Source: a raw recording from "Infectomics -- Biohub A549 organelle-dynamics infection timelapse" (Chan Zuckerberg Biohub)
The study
A collection of live 3D timelapses of A549 human lung adenocarcinoma cells carrying fluorescent reporters, filmed by light-sheet and label-free microscopy, uninfected or infected with Zika or dengue virus, to follow organelles during infection. With this marker there are 16 Zika fields (well B2) and 4 uninfected fields (well A2).

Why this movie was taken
It is one of the Zika fields (MOI 5), not chosen for what it shows, so it may be uneventful. Left panel, fluorescence: green is SEC61B (endoplasmic reticulum; the archive labels the well G3BP1, and SEC61B is inferred from the plate name and signal pattern); magenta is pAL17, a viral infection reporter. From general knowledge, not the record, flavivirus sensors of this kind are anchored in the endoplasmic reticulum and move into the nucleus once the viral protease cuts them. Right panel: label-free phase of the same field, one plane. 67 frames, 30 min apart, 3 to 36 h after infection (taking the archive's time as that of the first frame); 0.227 µm per pixel. Fluorescence is a projection that may not span the whole cell depth, shown with gamma 0.7 and fixed contrast; the brightest parts can saturate. Bleaching, drift and focus are uncorrected. Fields of one well may overlap.

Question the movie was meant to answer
Do the infection reporter, the endoplasmic reticulum signal and the cells' appearance change over time after Zika virus is added, and if so when and in which cells?

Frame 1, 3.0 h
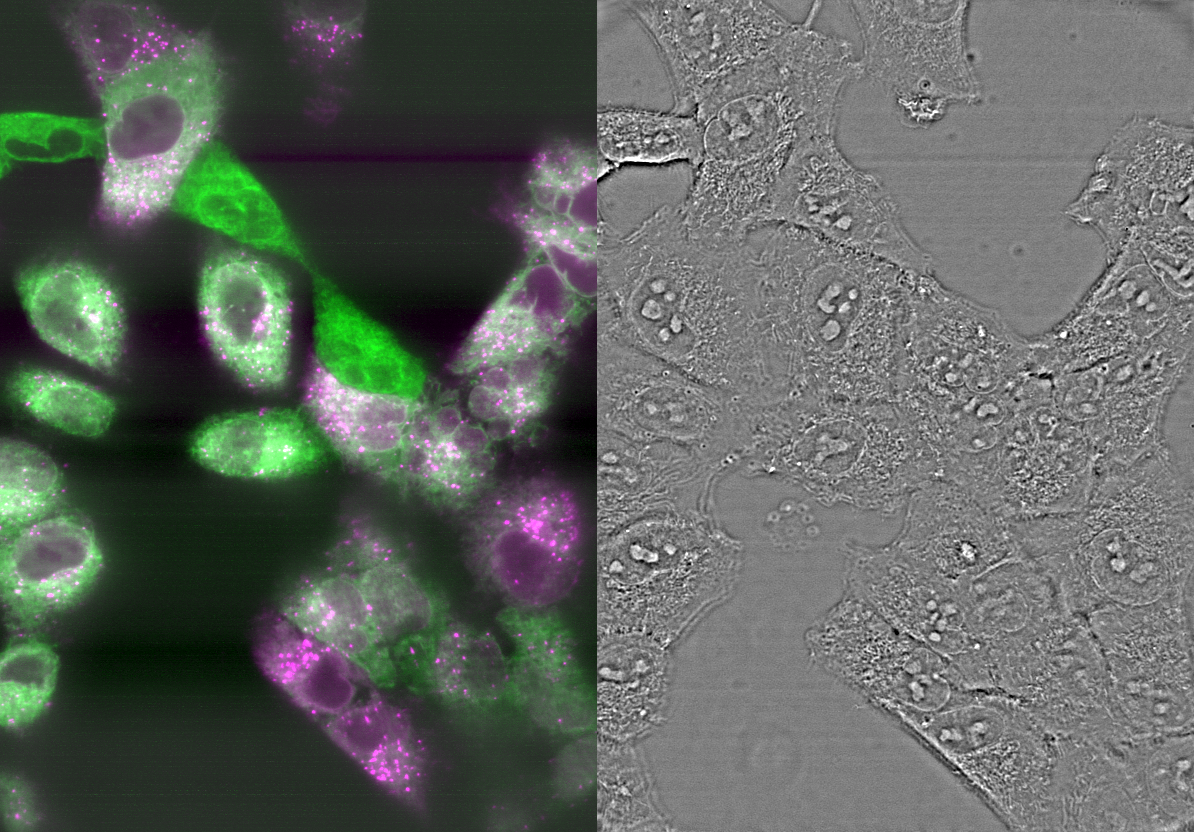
These A549 lung epithelial cells are the hosts, and their endoplasmic reticulum (ER) is where Zika would build its replication sites. From other work, flaviviruses enter through endosomes, translate one polyprotein at the ER, cut it partly with the viral NS2B-NS3 protease, and reshape ER membranes for genome copying and assembly. SEC61B, a translocon subunit, should report that membrane. If pAL17 is ER-anchored as expected, protease cleavage should release it into the nucleus, so the experiment asks which cells make that switch and when.

At 3 h the cells look healthy: in phase they are flat and spread, touch their neighbours, and have clear nuclear outlines and prominent nucleoli. SEC61B fills the cytoplasm and rims many nuclei. In many reporter-positive cells pAL17 follows it through the cytoplasm and around the nucleus, as an ER-anchored protein should, and also forms puncta, perhaps endolysosomes or aggregates. Several cells with strong SEC61B show no pAL17 above background and so cannot report infection. Some nuclei, including those of the low-SEC61B cells near the lower gap and at the right, already contain diffuse pAL17. Nuclei in uninfected fields do too at this time, so it is baseline, and infection must be judged as a rise within each cell.

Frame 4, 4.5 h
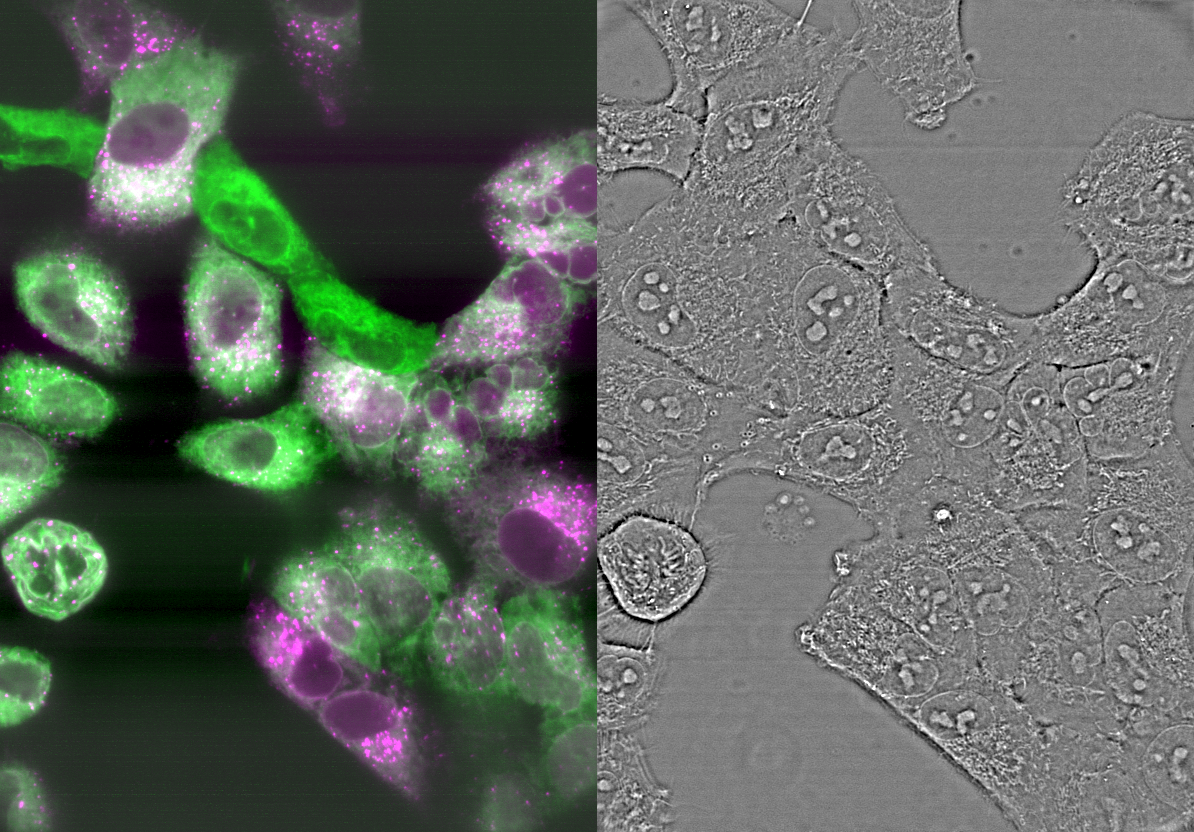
One cell at the left edge is entering mitosis, so host division continues at this stage. By 4.0 h it had contracted around a still intact, indented nucleus that held diffuse pAL17; by 4.5 h it is round, held by retraction fibres, and has lost its nuclear outline and nucleoli. SEC61B now lies in bright curved cisternae around dark areas that probably hold chromosomes and spindle, the usual mitotic ER arrangement in other cells, so this is unlikely to be viral remodelling. The nuclear pAL17 pool is gone, presumably diluted into the cytoplasm when the envelope opened, while puncta persist. Division can therefore reset the nuclear reporter without any change in infection.

Elsewhere the cells stay spread and keep their ER pattern. Nuclear pAL17 in the low-SEC61B cells looks a little clearer, but sharper focus could explain this, and puncta gather beside those nuclei. No cell makes a convincing infection switch.

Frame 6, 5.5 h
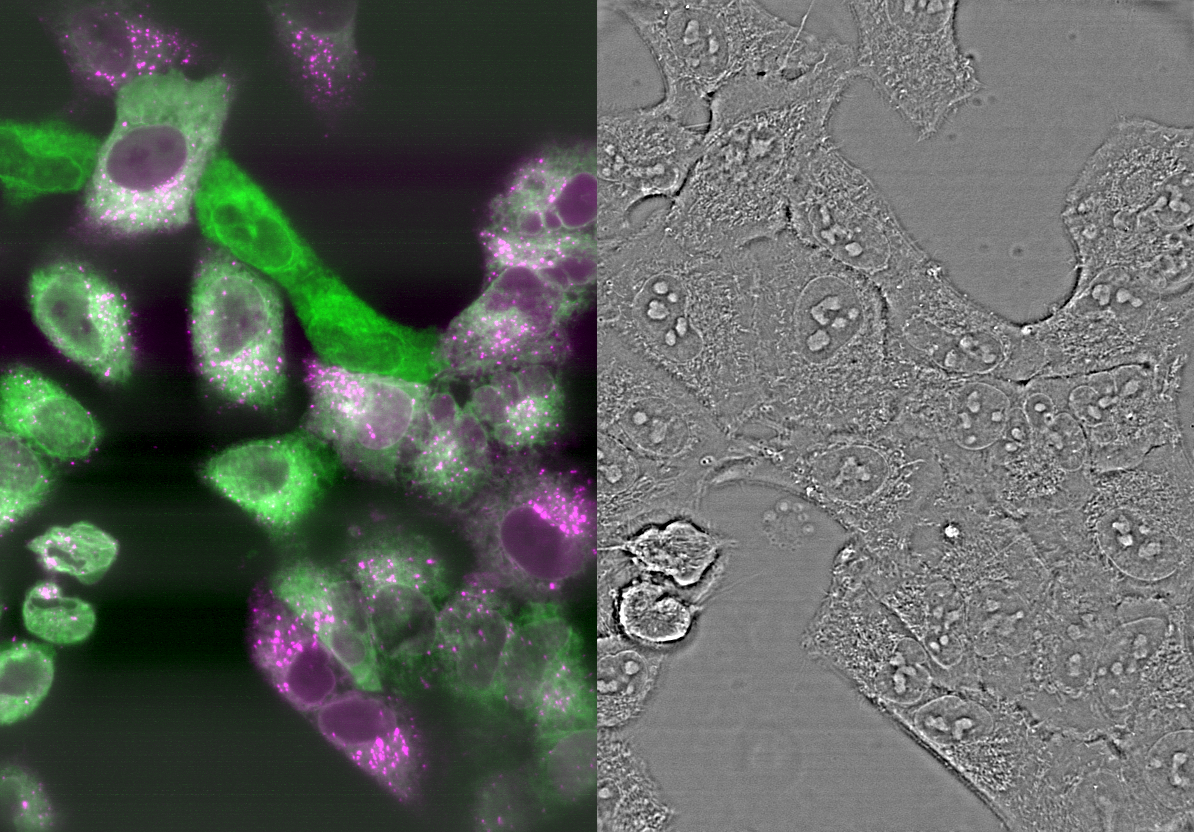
The mitotic host cell completes chromosome segregation and splits into two daughters, so early Zika exposure has not visibly blocked its division. At 5.0 h SEC61B was confined to a bright peripheral shell around one central clearing, consistent with ER being excluded from a metaphase spindle and its chromosomes. By 5.5 h two smaller, rounded bodies lie side by side, each with SEC61B around its own dark clearing, probably the segregated chromatin. About 1.5 h from rounding to cleavage suggests that the spindle checkpoint was satisfied without a long arrest.

The daughters share both ER and pAL17 puncta, and many puncta collect on the sides facing each other. Membrane-bound organelles or aggregates excluded from the spindle could be inherited this way. Neither daughter shows a clear nuclear pAL17 pool yet; its return after the envelope re-forms would not by itself mean infection.

In the interphase cells, nuclear pAL17 shows no sustained rise and the ER is not reorganised; puncta only shift position. No infection switch is evident.

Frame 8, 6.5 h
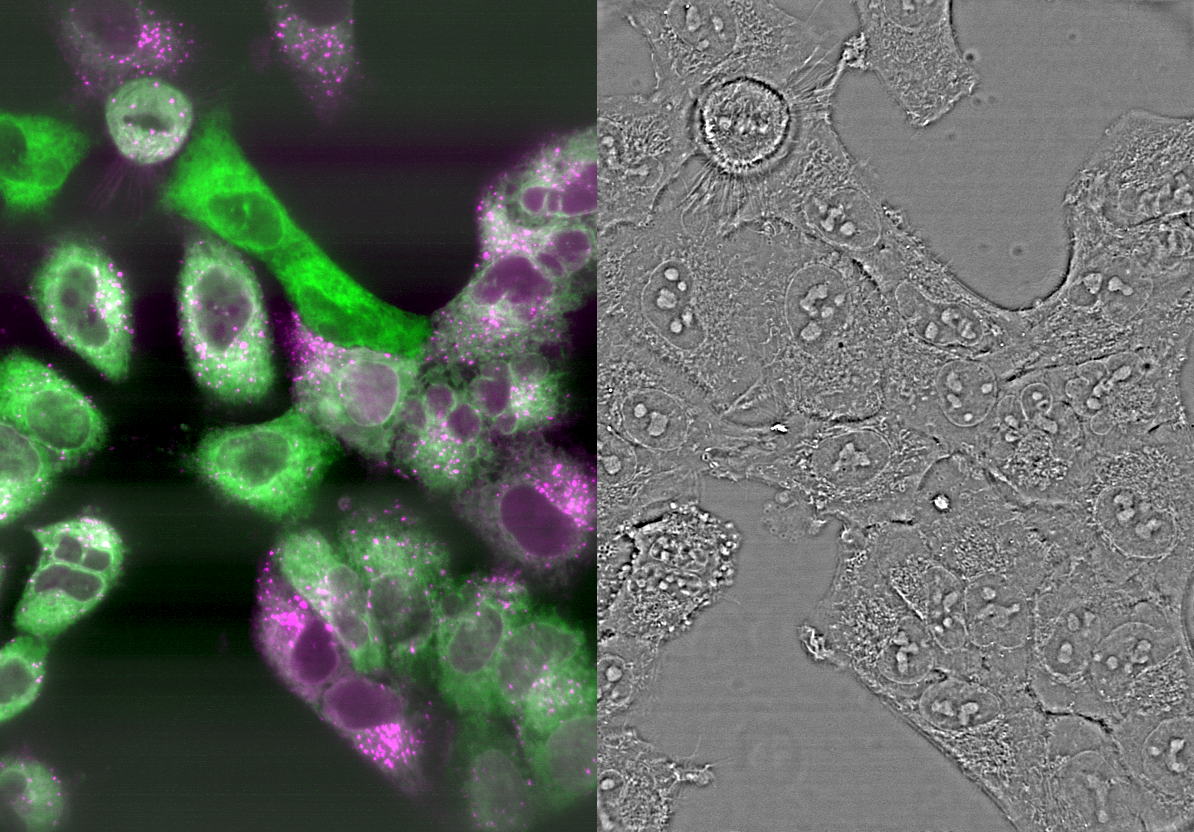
A second host cell, near the upper gap, enters mitosis, so division continues. Its nucleus still held diffuse pAL17 at 5.5 h. By 6.0 h it had rounded up and lost that pool, as expected when the envelope opens. At 6.5 h SEC61B surrounds a narrow central bar, probably the metaphase plate seen edge-on. Its retraction fibres carry faint pAL17, so some reporter probably lies in the plasma membrane or cytosol, not only the ER.

The first pair of daughters leaves mitosis: they begin flattening by 6.0 h, and at 6.5 h SEC61B outlines their nuclei as the ER re-wraps the chromatin. Membrane appears to split the upper daughter's nucleus into two compartments, suggesting lobing or a segregation error, although overlap is possible. Neither has regained strong nuclear pAL17.

Elsewhere the ER keeps its pattern. Nuclear pAL17 stands out more in the lobed or multiple nuclei at the right, but their outlines sharpen too, so focus may explain it; no infection switch is convincing.

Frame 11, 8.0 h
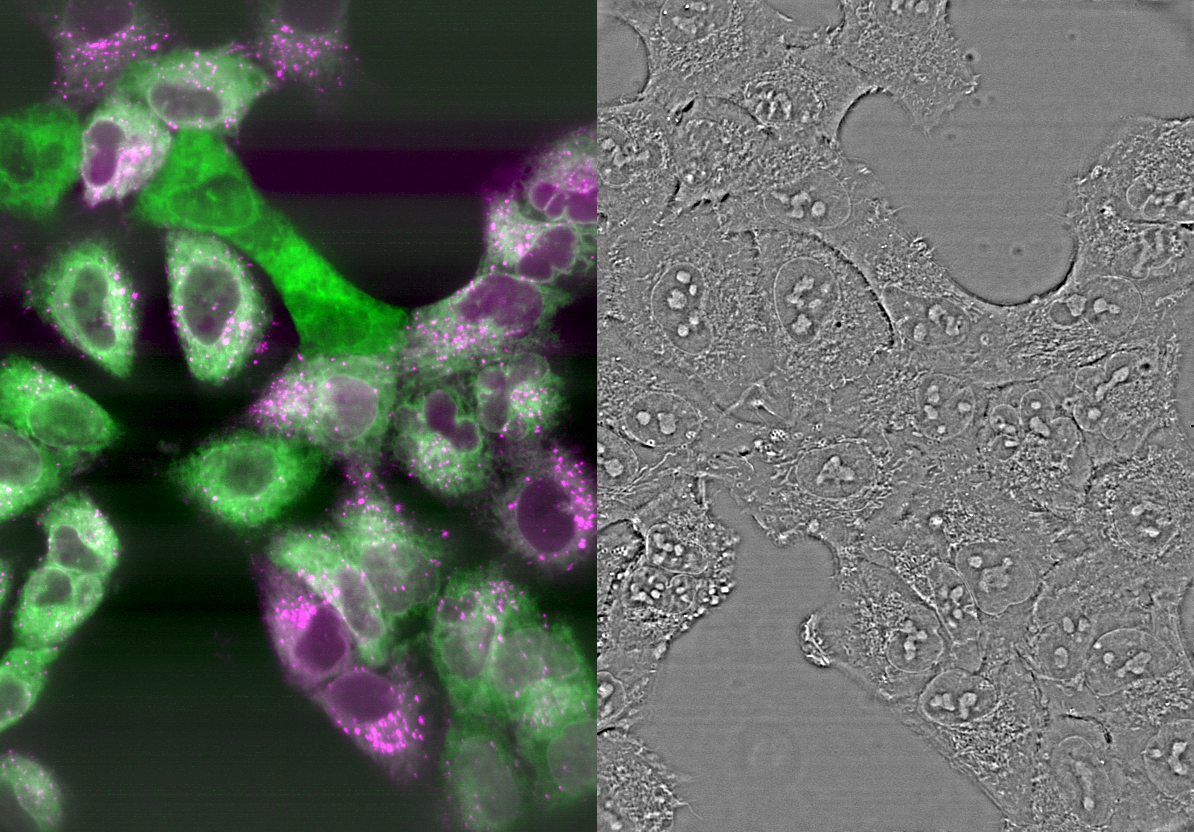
The second mitotic host cell completes division and its daughters return to interphase, again without a long arrest. It has cleaved into two round bodies by 7.0 h, which flatten by 7.5 h as SEC61B-labelled ER encloses their nuclei. The lower daughter regains clear nuclear pAL17 between 7.5 and 8.0 h, also holding many puncta, whereas its sister's nuclear signal stays weak. Such fast recovery after the envelope re-forms suggests re-import of soluble reporter. The difference may reflect unequal inheritance or the lower daughter's more compact shape, rather than new protease activity, though one frame pair cannot exclude that.

The older daughters keep spreading, and nucleoli are now visible, so nuclear function is probably resuming. ER membrane now divides the lower one's nucleus into compartments and the upper one's looks lobed, so irregular nuclei may affect both; their nuclear pAL17 remains low.

Non-dividing cells show no sustained nuclear rise or ER remodelling, so infection remains undetected.

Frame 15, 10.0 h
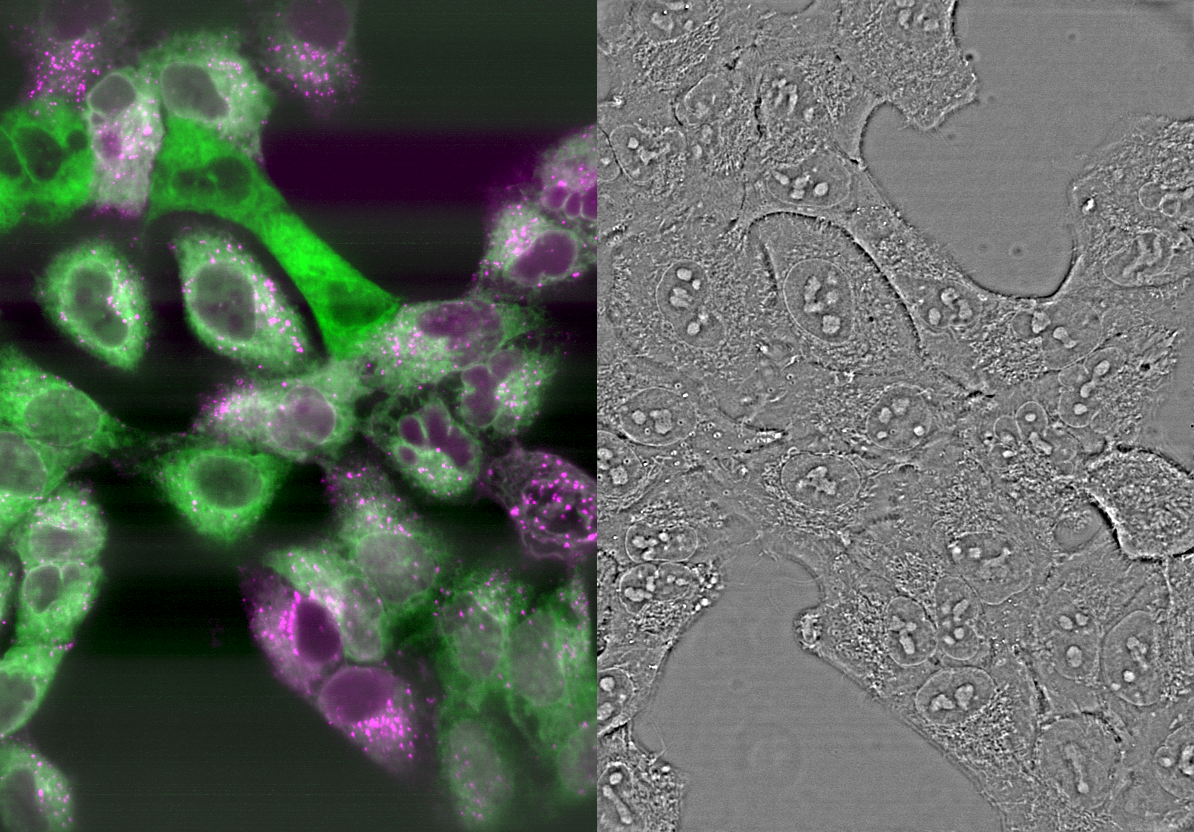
A third host cell, one of the low-SEC61B cells with strong nuclear pAL17 at the right edge, enters mitosis. Its nucleus keeps that pool through 9.5 h. By 10.0 h the cell has rounded up, its nuclear outline and nucleoli have gone, and pAL17 puncta crowd around a darker interior, probably holding the chromosomes and spindle. The diffuse pool most likely dispersed when the envelope opened, so even one of the field's strongest nuclear signals has not stopped the cell from dividing.

The recent daughter that regained nuclear pAL17 by 8.0 h shows no further rise: as it elongates, its nuclear signal weakens and the nucleus looks lobed. That favours re-import plus a compact shape over protease activity, although overlying cytoplasm may contribute.

Beside the multilobed nucleus near the right, a neighbour's lobes look richer in pAL17 at 10.0 h, but mainly in this frame, so focus may explain it. Elsewhere the ER keeps its network and nuclear rims, and no infection switch is convincing.

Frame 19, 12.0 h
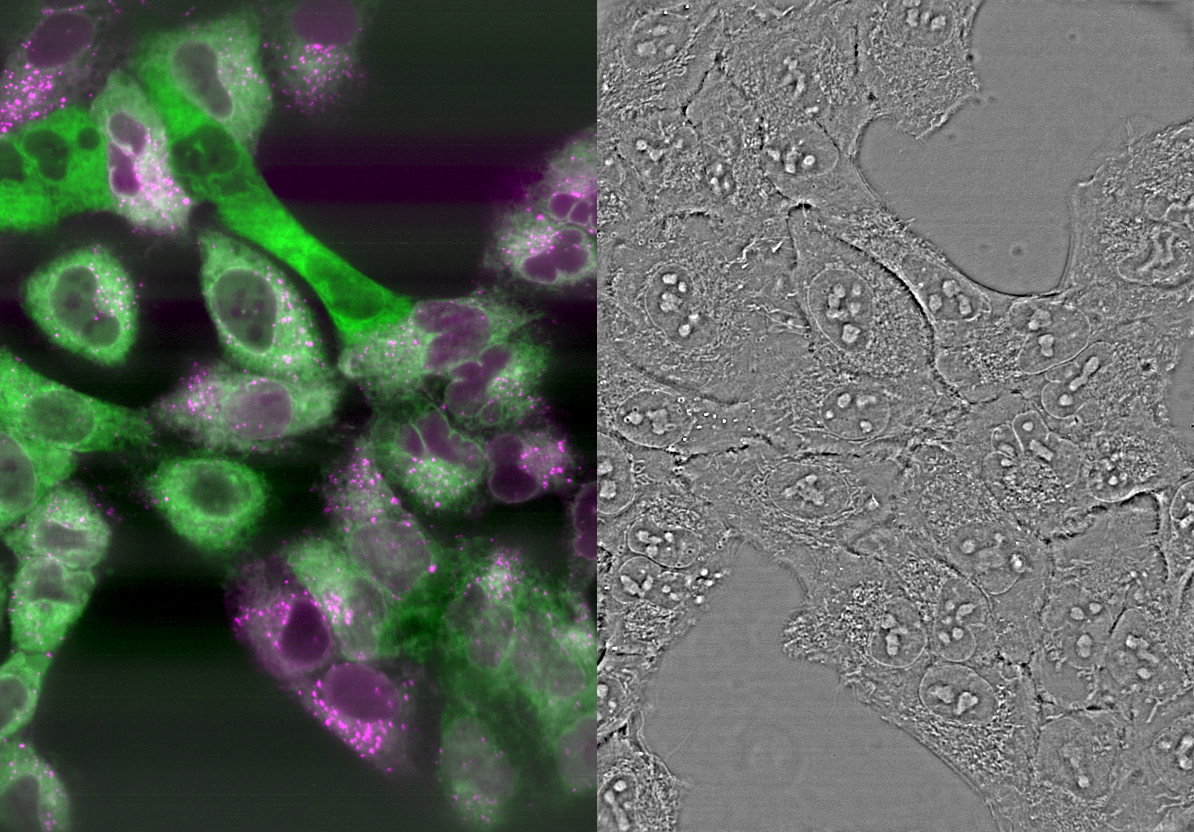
The third dividing host cell completes mitosis and rebuilds its nuclei, so Zika exposure still imposes no visible mitotic block. At 10.5 h pAL17 puncta surround a dark, plate-like clearing, probably the aligned chromosomes. By 11.0 h the cell has cleaved into two rounded daughters, and by 11.5 h they are flattening.

Nuclear pAL17 returns quickly: it is visible in both daughters by 11.5 h, and by 12.0 h the better-seen one has a distinct pool in a bilobed nucleus, with puncta massed to one side. Because the mother carried a strong nuclear pool before division, the daughters have probably re-imported inherited soluble reporter as their envelopes re-formed; this adds no evidence for new protease cleavage.

In the neighbouring lobed nuclei, pAL17 fades around 11.0 to 11.5 h and reappears at 12.0 h as nuclear rims sharpen, supporting focus rather than infection. The ER elsewhere keeps its perinuclear and network pattern, and no cell makes a sustained switch.

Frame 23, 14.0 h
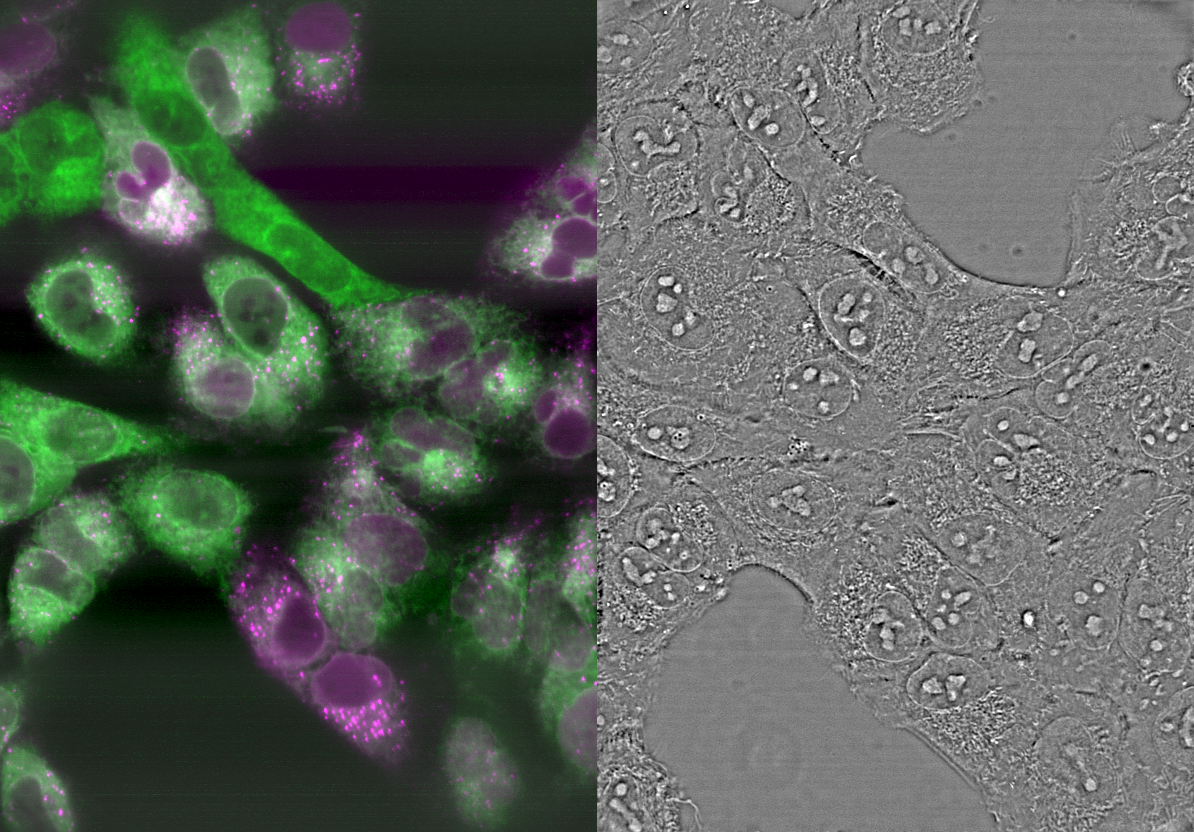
No host cell in full view divides in this interval, and the movie still gives no convincing rise in nuclear pAL17. The epithelium mainly rearranges: the reporter-positive cell below the large central cell moves in and rounds up against it, so their ER signals now abut or overlap. This looks like ordinary motility, and nucleoli remain distinct across the field.

The lobed cell near the upper left is the pAL17-rich daughter of the second division, and its nucleus has become more lobed since that mitosis. pAL17 stays high in the larger lobes, while a small compartment beside them looks much paler from 13.0 h. Poorer import into a partly separate compartment could explain that, or cytoplasm folded between lobes. Puncta and ER crowd into a bright mass against this nucleus, and SEC61B also looks more concentrated beside lobed nuclei right of centre. Nuclear pAL17 weakens rather than rises in the upper of those cells, so this gathering precedes any reporter switch. Comparable compact masses were not found in two uninfected fields, which makes early viral ER remodelling plausible, although organelle repositioning remains possible.

